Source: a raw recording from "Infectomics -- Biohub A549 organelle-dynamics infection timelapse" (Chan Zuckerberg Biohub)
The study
Live A549 human lung adenocarcinoma cells carrying fluorescent reporters are imaged in 3D over time on Mantis, a combined label-free and light-sheet microscope, to follow organelles with and without flavivirus. With this marker there are 30 Zika fields (five wells) and 6 uninfected fields (one well).

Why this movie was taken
It is one field of that collection, not chosen for what it shows, and may be uneventful. Virus was given at MOI 5, before filming begins. Left: fluorescence, green = TOMM20 (mitochondria), magenta = pAL17 (viral infection reporter). The record does not say how pAL17 works; from general knowledge, such sensors are anchored in the endoplasmic reticulum and move into the nucleus once cut by the viral protease. Right: label-free phase of the same field, one plane. 61 frames, 30 min apart, 5 to 35 h after infection (taking the archive's 'hours post perturbation' as the first frame); 0.227 µm per pixel. Fluorescence is a projection that may not span the whole cell depth, shown at gamma 0.7 with fixed contrast; the brightest parts can saturate. Bleaching, drift and focus are uncorrected.

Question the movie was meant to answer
Do the mitochondria, the reporter's brightness and location, and the cells' shape and number change over this period, and if so when and in which cells?

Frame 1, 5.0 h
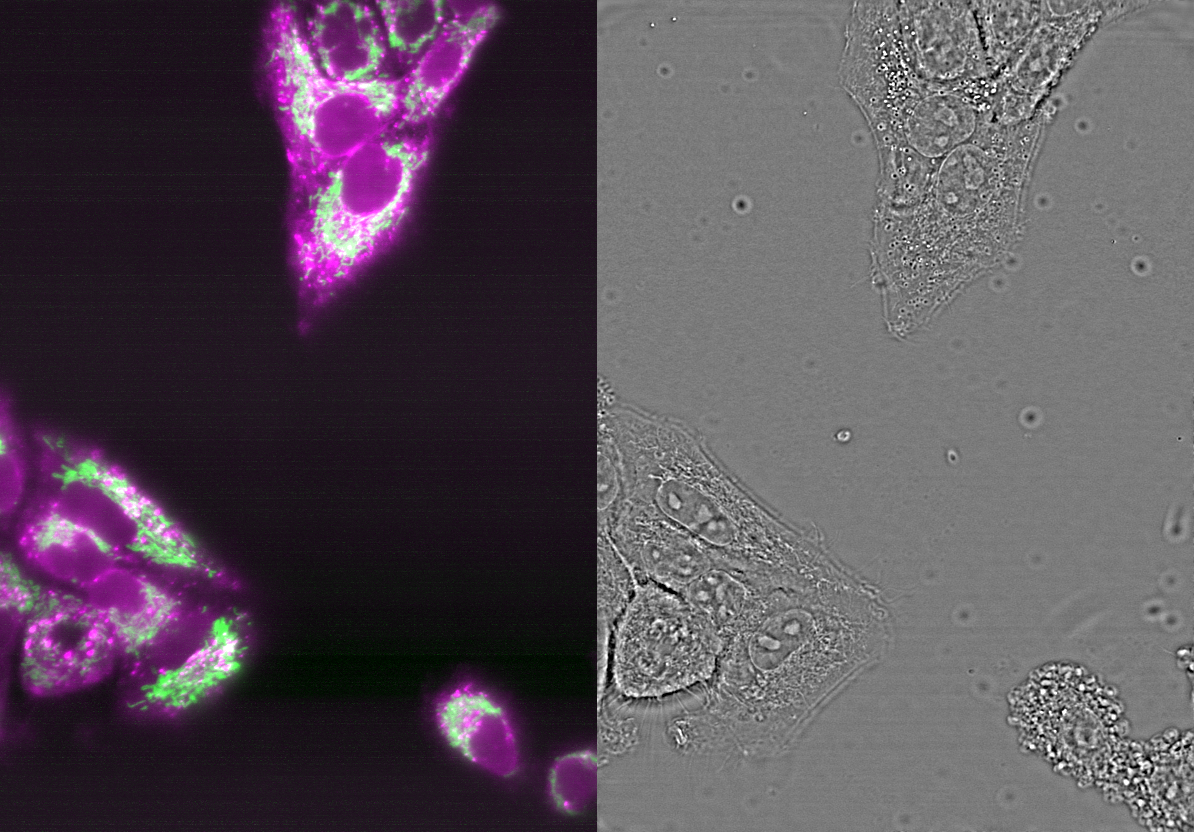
These A549 cells are growing as small epithelial islands with open space between them, and at 5 h most look healthy. They are flat and spread, with thin margins, intact nuclei and clear nucleoli in phase. TOMM20, part of the outer-membrane import machinery, marks mitochondria as short tubules and threads massed beside the nuclei and reaching into the cytoplasm, as expected of a network still balancing fission and fusion.

Zika virus enters by endocytosis, translates its genome at the ER and builds replication sites from ER membrane. Its NS2B-NS3 protease cuts the viral polyprotein and, if pAL17 works like a published Zika sensor that moves to the nucleus once cleaved (PMC5850402), would also free the reporter to enter the nucleus. The movie can test whether that shift occurs, and whether mitochondrial change or cell loss follows.

The starting state is already mixed. pAL17 fills two nuclei in the upper island about as brightly as their cytoplasm, while some other nuclei are darker than theirs. Uninfected fields show similar nuclei at this time, so this is probably baseline reporter, and later change within each cell will be more telling. Bright pAL17 puncta may be reporter aggregates or lysosomes. One cell in the lower island is probably in mitosis: it is thick and compact, hangs on fine retraction fibres, and excludes pAL17 from its centre, where condensed chromosomes would lie. The granular, knobbly-edged cells apart from the islands look different, possibly stressed, but infection cannot be assumed as the cause.

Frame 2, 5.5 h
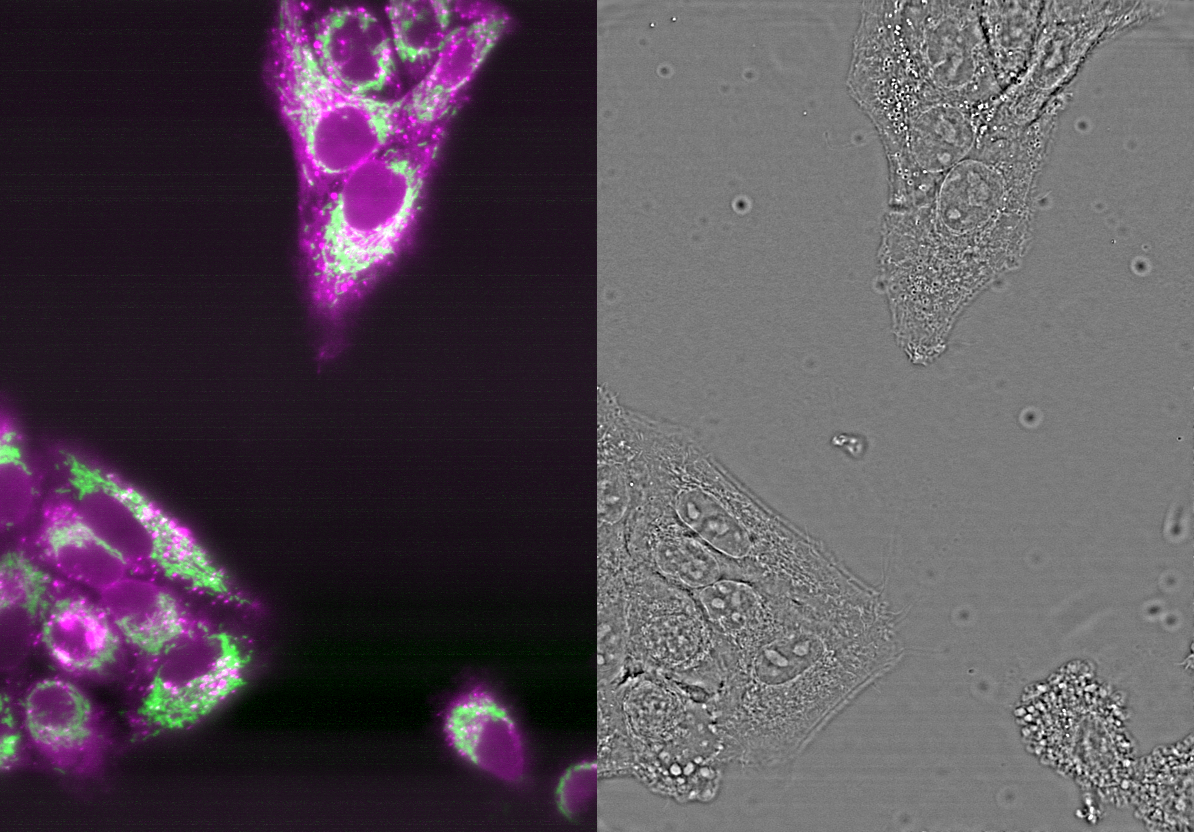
The thick mitotic cell of the lower island has almost certainly finished dividing within this half hour. Its dark outline and fibres have gone, and two flattening cells now occupy its place, each with mitochondria ringing a small, finely granular nucleus that lacks the large nucleoli of its neighbours, as expected just after the nuclear envelope re-forms. In the upper daughter the pAL17 puncta have gathered into large bright clumps against the nucleus, while the lower one has a vesicle-rich, blebbing edge, common as cells respread. The clumps could be gathered ER membrane or lysosomes, and do not by themselves indicate infection.

The other epithelial cells are still crawling and rearranging, with no clear sign of new viral protease activity. The tip cell of the upper island pushes further into open space while debris on the substrate stays put, so this is migration, not stage drift. TOMM20 still marks a perinuclear network of short tubules, and the same two upper nuclei remain full of pAL17, as expected if that signal is largely baseline.

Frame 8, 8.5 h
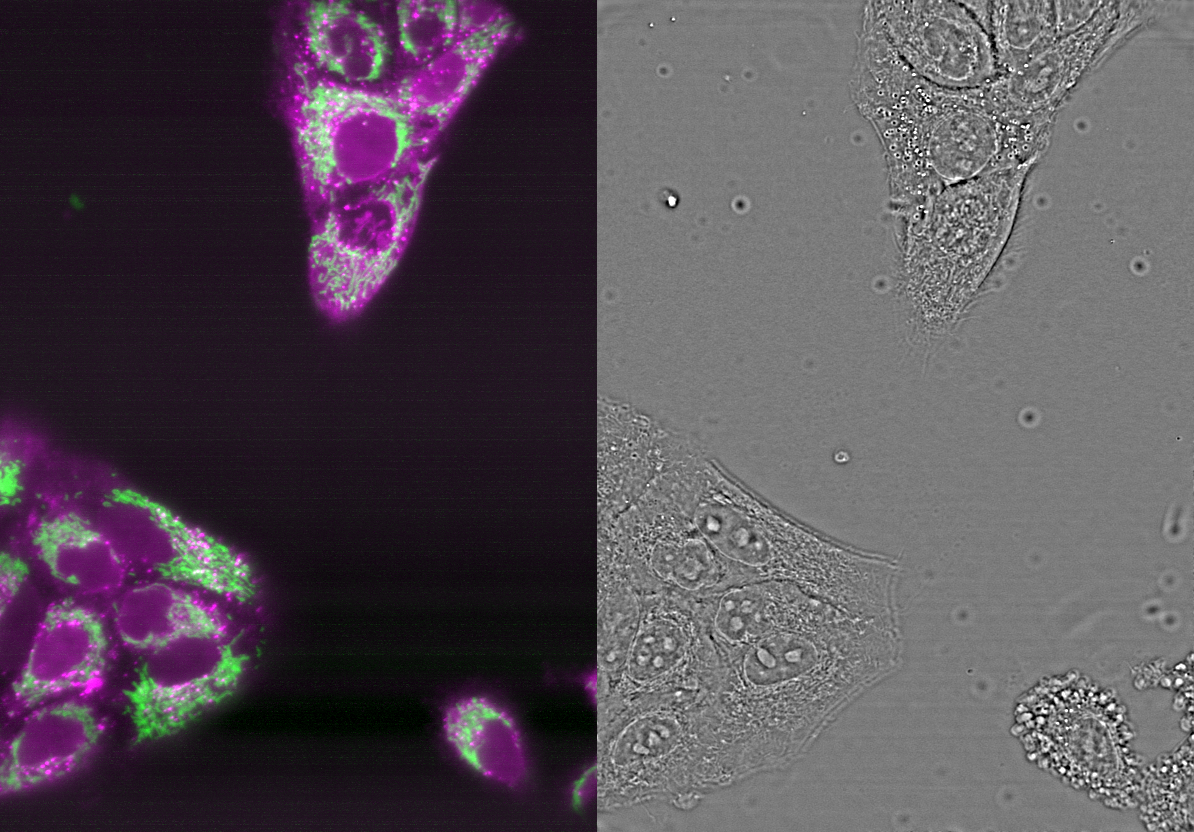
The tip cell of the upper island is probably entering mitosis. Through 8.0 h it stayed spread, with a smooth pAL17-filled nucleus. By 8.5 h it has pulled in, leaving fine retraction fibres at its tip and a thick, sharply outlined side. Its nucleoli and nuclear outline are hard to make out, and pAL17 there has become patchy, as if condensing chromosomes exclude it. Sudden stress could also cause retraction, but its mitochondria remain threadlike, so this looks like cell-cycle entry rather than death. The reporter's redistribution here is therefore not evidence of viral protease.

In the lower island, the two new daughters flatten early, losing most of the vesicle-rich edge by 6.5 h. Their nuclei enlarge and show clear nucleoli, and the juxtanuclear pAL17 clumps break into scattered puncta and a smaller clump between the cells, with organelles redistributing as expected in early G1. Elsewhere, TOMM20 networks persist and no other nucleus clearly gains pAL17, so infection is not yet evident.

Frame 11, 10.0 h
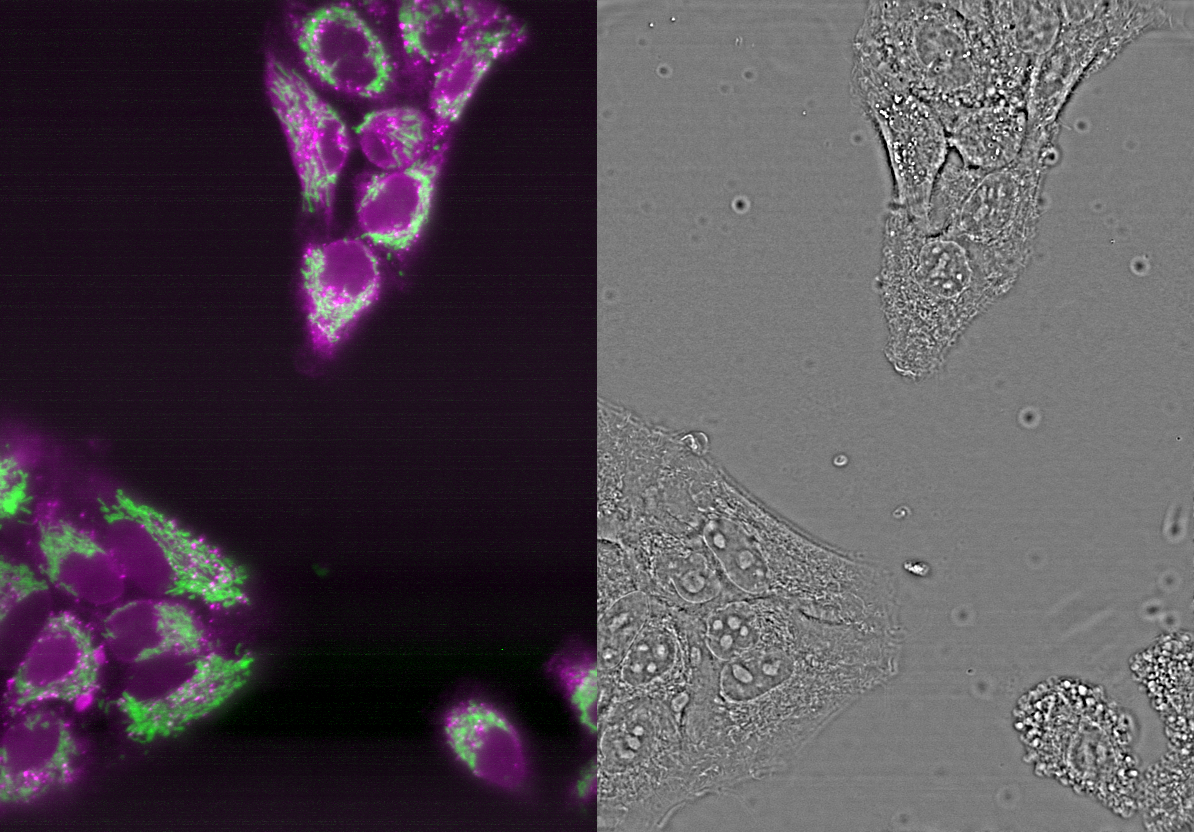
Two neighbouring cells of the upper island have divided in quick succession, confirming the mitosis suspected in the tip cell. By 9.0 h that cell had split into two compact daughters, and by 9.5 h they were flattening around re-formed nuclei. The cell behind it then followed. Still spread at 9.0 h, it had rounded by 9.5 h with retraction fibres and less pAL17 in its centre, and by 10.0 h it had become two thick-edged cells, still respreading.

The tip cell's daughters regain smooth, pAL17-filled nuclei within about half an hour of separating. Probably the parent's reporter mixed with the cytoplasm when the nuclear envelope broke down and was re-imported afterwards, so no new protease cleavage is needed. TOMM20 shows threadlike mitochondria shared between daughters, fanning outward in the lower one at 9.0 h.

These cells can therefore still complete mitosis, whether or not they are infected. The lower island and granular cells show no clear reporter shift or mitochondrial collapse.

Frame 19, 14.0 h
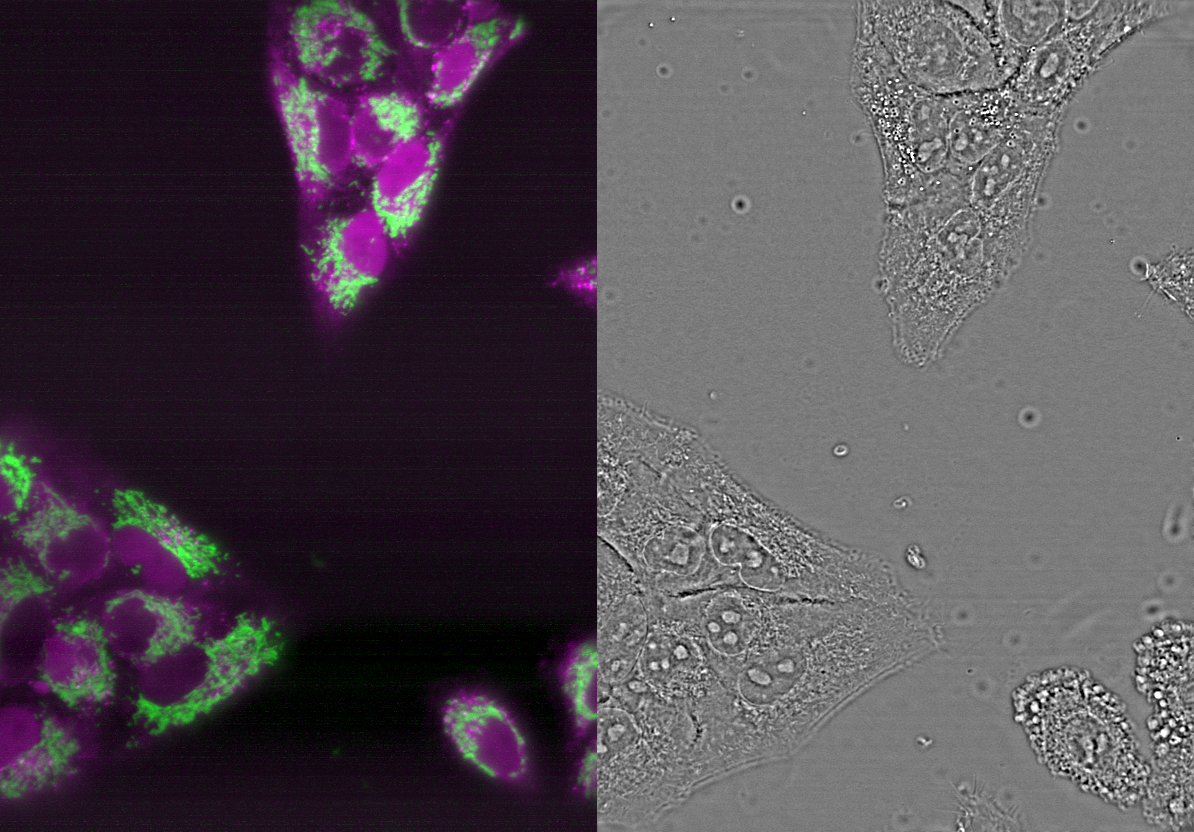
The upper island is recovering from its divisions, and some of its nuclei now hold more pAL17. The second pair of daughters respreads and closes the gap between them by 11.5 h, regaining interphase nuclei with clear nucleoli. Over the following hours pAL17 becomes brighter in the tip cell's daughters, and by 14.0 h it also fills a nucleus at the island's far edge, where no division was seen. That cell is the better candidate for early protease cleavage, since continuing re-import after mitosis could explain the daughters. A change in nuclear height or position could also contribute, so infection remains unproven.

The lower island provides a useful contrast: its nuclei stay dim while pAL17 puncta thin out and the large clump fades, perhaps through dispersal or lysosomal turnover. Its lead cell crawls outward, carrying threadlike mitochondria with it. TOMM20 networks persist in both islands and no cell visibly dies, so any viral activity has not yet disrupted mitochondria or motility.

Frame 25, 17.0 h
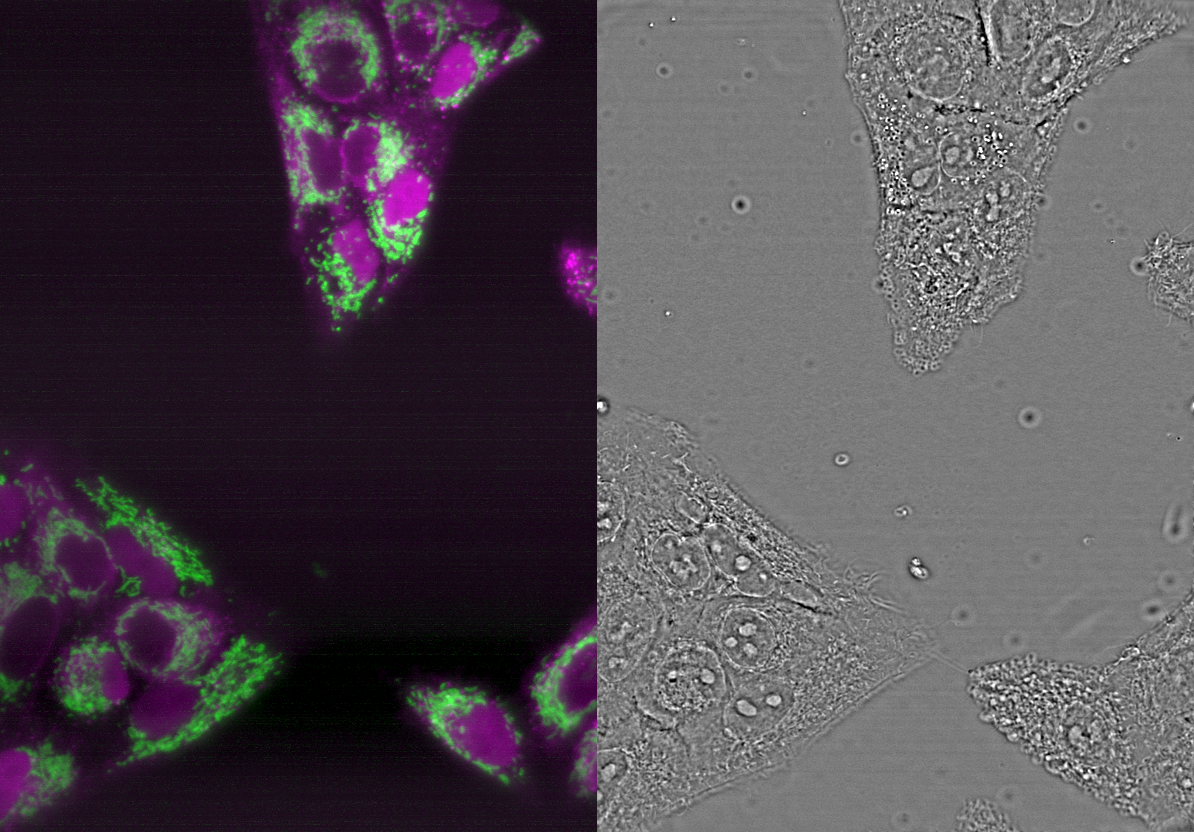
The upper island's cells are diverging, with the first hint of cytoplasmic stress in the tip cell's daughters. Both were fairly smooth at 14.0 h, but by 17.0 h the leading one is granular, with dark vesicle-like spots around its nucleus and a beaded margin. Its TOMM20 network is broken into shorter pieces with gaps, perhaps where vesicles or swollen ER displace mitochondria. Zika can vacuolate ER in other cells, but lysosomes or ordinary stress could look similar. Its nuclear pAL17 becomes dimmer and uneven, while its sister and the far-edge cell keep intensely filled nuclei.

The lower island now joins in, and in cells that divided at least ten hours ago. The daughter at its lower corner brightens in the nucleus between 15 and 17 h until it is over twice as bright as its cytoplasm, and its sister's nucleus also stands out as it is pushed aside by a compact mass of mitochondria. So long after mitosis, protease cleavage is more likely than re-import, though unproven. The leading cells keep dim or unchanged nuclei and threadlike mitochondria, which suggests uneven infection.

The granular cell across the gap is not dying: from 15.0 h it elongates and extends a front toward the lower island, drawing mitochondria and pAL17 puncta into it. Granularity alone was therefore a poor sign of failing health.

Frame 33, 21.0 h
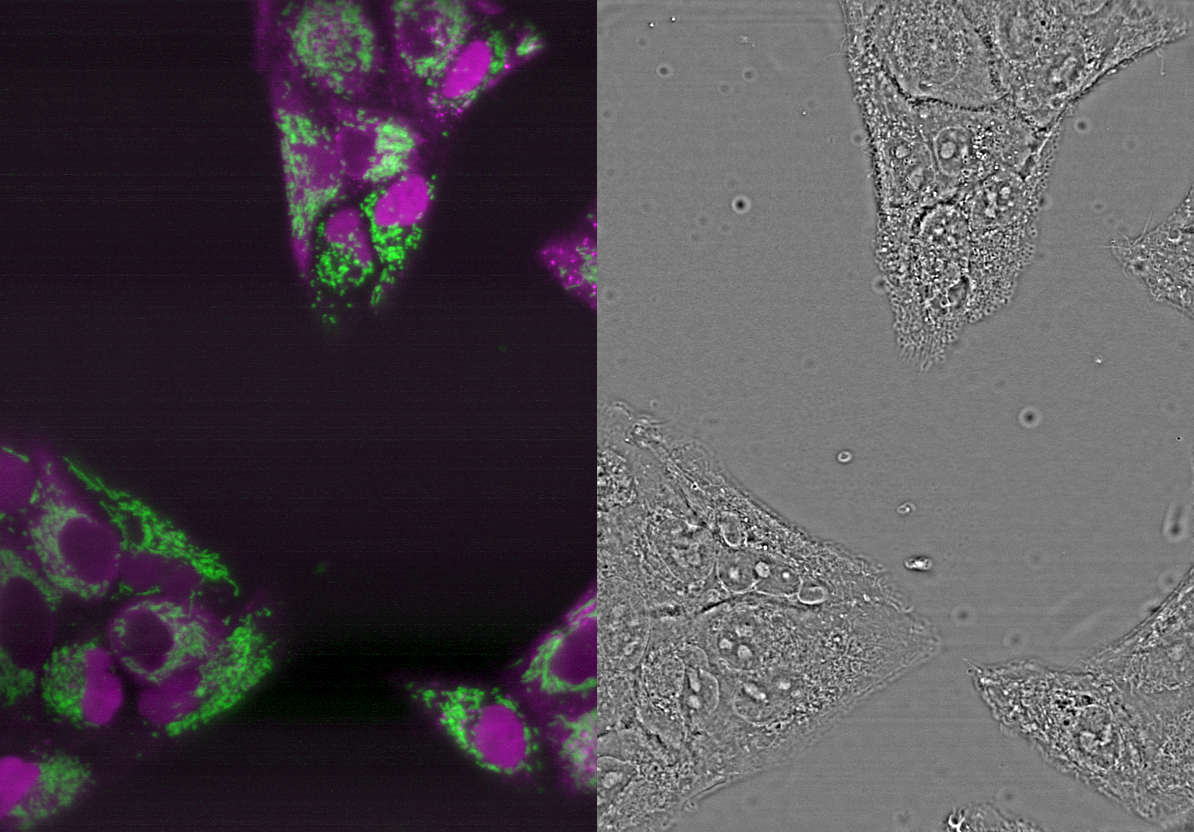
Nuclear pAL17 is spreading to more cells, now on both sides of the gap. In the lower island it keeps rising in the two daughters that had begun to fill by 17 h, one beside a compact mitochondrial mass and one at the lower corner, and it now also climbs in a third cell near the lower edge, while other nuclei stay darker than their cytoplasm. The elongated cell facing the island also gains nuclear pAL17, by nearly half, as its nucleus becomes rounder. None of these cells visibly divides during this interval, so re-import after mitosis is an unlikely cause. Cleavage in some cells but not others would fit uneven infection, although nuclear rounding could also concentrate the signal. The nucleus beside the mitochondrial mass is pressed into an indented crescent. Zika replication membranes can gather on one side of the nucleus in A549 cells (PMC13288479), but nothing here labels them.

The tip cell's daughters continue to change: their TOMM20 network is now mostly short rods and dots, and the leader's nucleus is smaller and dimmer, beside sharply outlined, vacuole-like structures. Fission or displacement by swollen membranes could explain this. Yet the lower island's brightening cells keep dense mitochondria and its leading edges keep threadlike networks, so a nuclear pAL17 rise does not immediately bring fragmentation.

At the rear edge of the lower island, a cell rounds on retraction fibres at 19.0–19.5 h and respreads by 20.5 h, probably a division partly out of view. No cell visibly dies.

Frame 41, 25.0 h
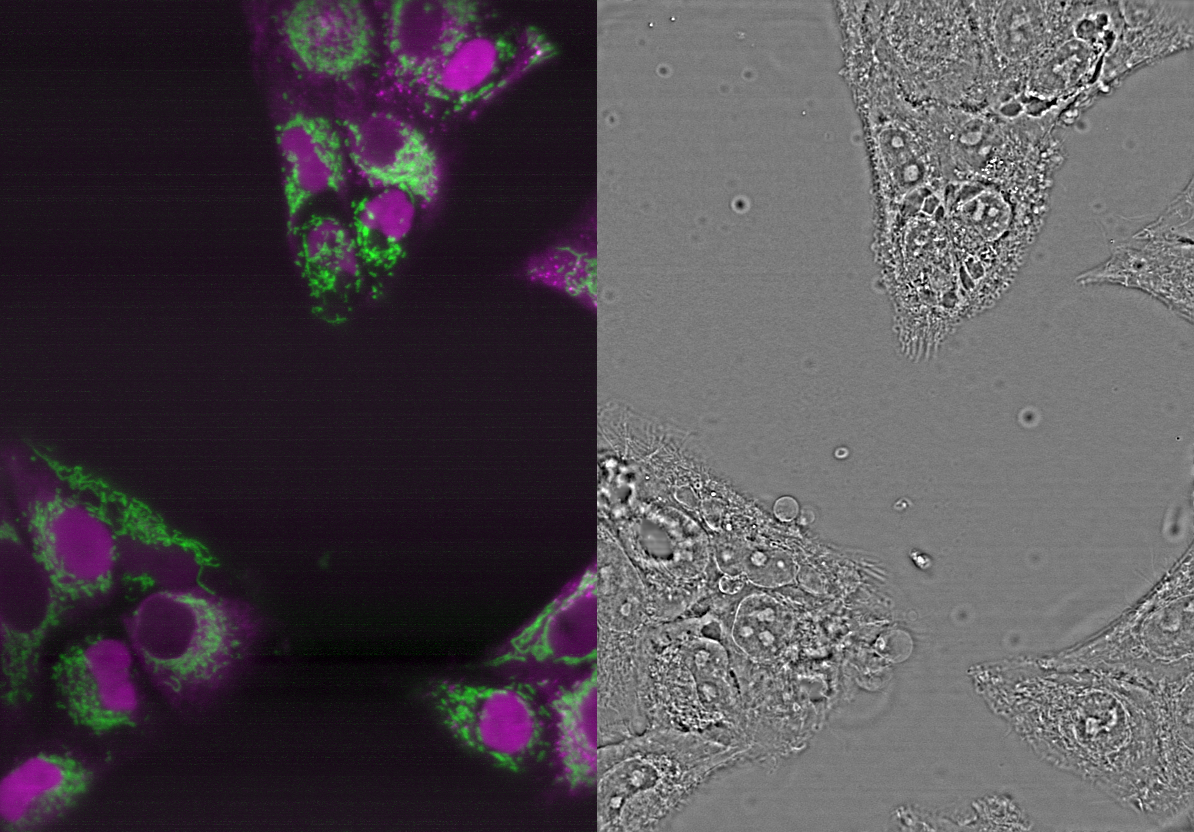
The first clear cell death occurs in a cell with rising nuclear pAL17, the one near the lower edge of the lower island. Its nucleus keeps brightening to 23.0 h while TOMM20 still marks a dense mitochondrial mass. By 23.5 h the cell has collapsed into blebs, with a shrunken nucleus and its mitochondrial mass gone. By 24.0 h its fluorescence has almost vanished, and by 24.5 h only pale, ballooned membranes remain, suggesting the plasma membrane ruptured and the contents leaked out. Apoptosis followed by lysis fits, but other lytic deaths would too. Death following a reporter rise strengthens the case for infection without proving it. A second pAL17-filled nucleus, at the field's edge, also disappears between 23.0 and 24.5 h. Blebs and a ballooned vacuole beside it favour death, but it shifts toward the edge as it fades and may partly have slid out of view.

A previously dim nucleus in the lower island fills gradually with pAL17, nearly tripling without division, as does one on the upper island's flank. That flank cell comes from the second division at 10 h, and its sister stays dim, so the two daughters have parted ways. Protease activity may therefore be spreading. The tip cell's daughters become more vacuolated, while the dead cell's dim-nucleus neighbour keeps threadlike mitochondria.

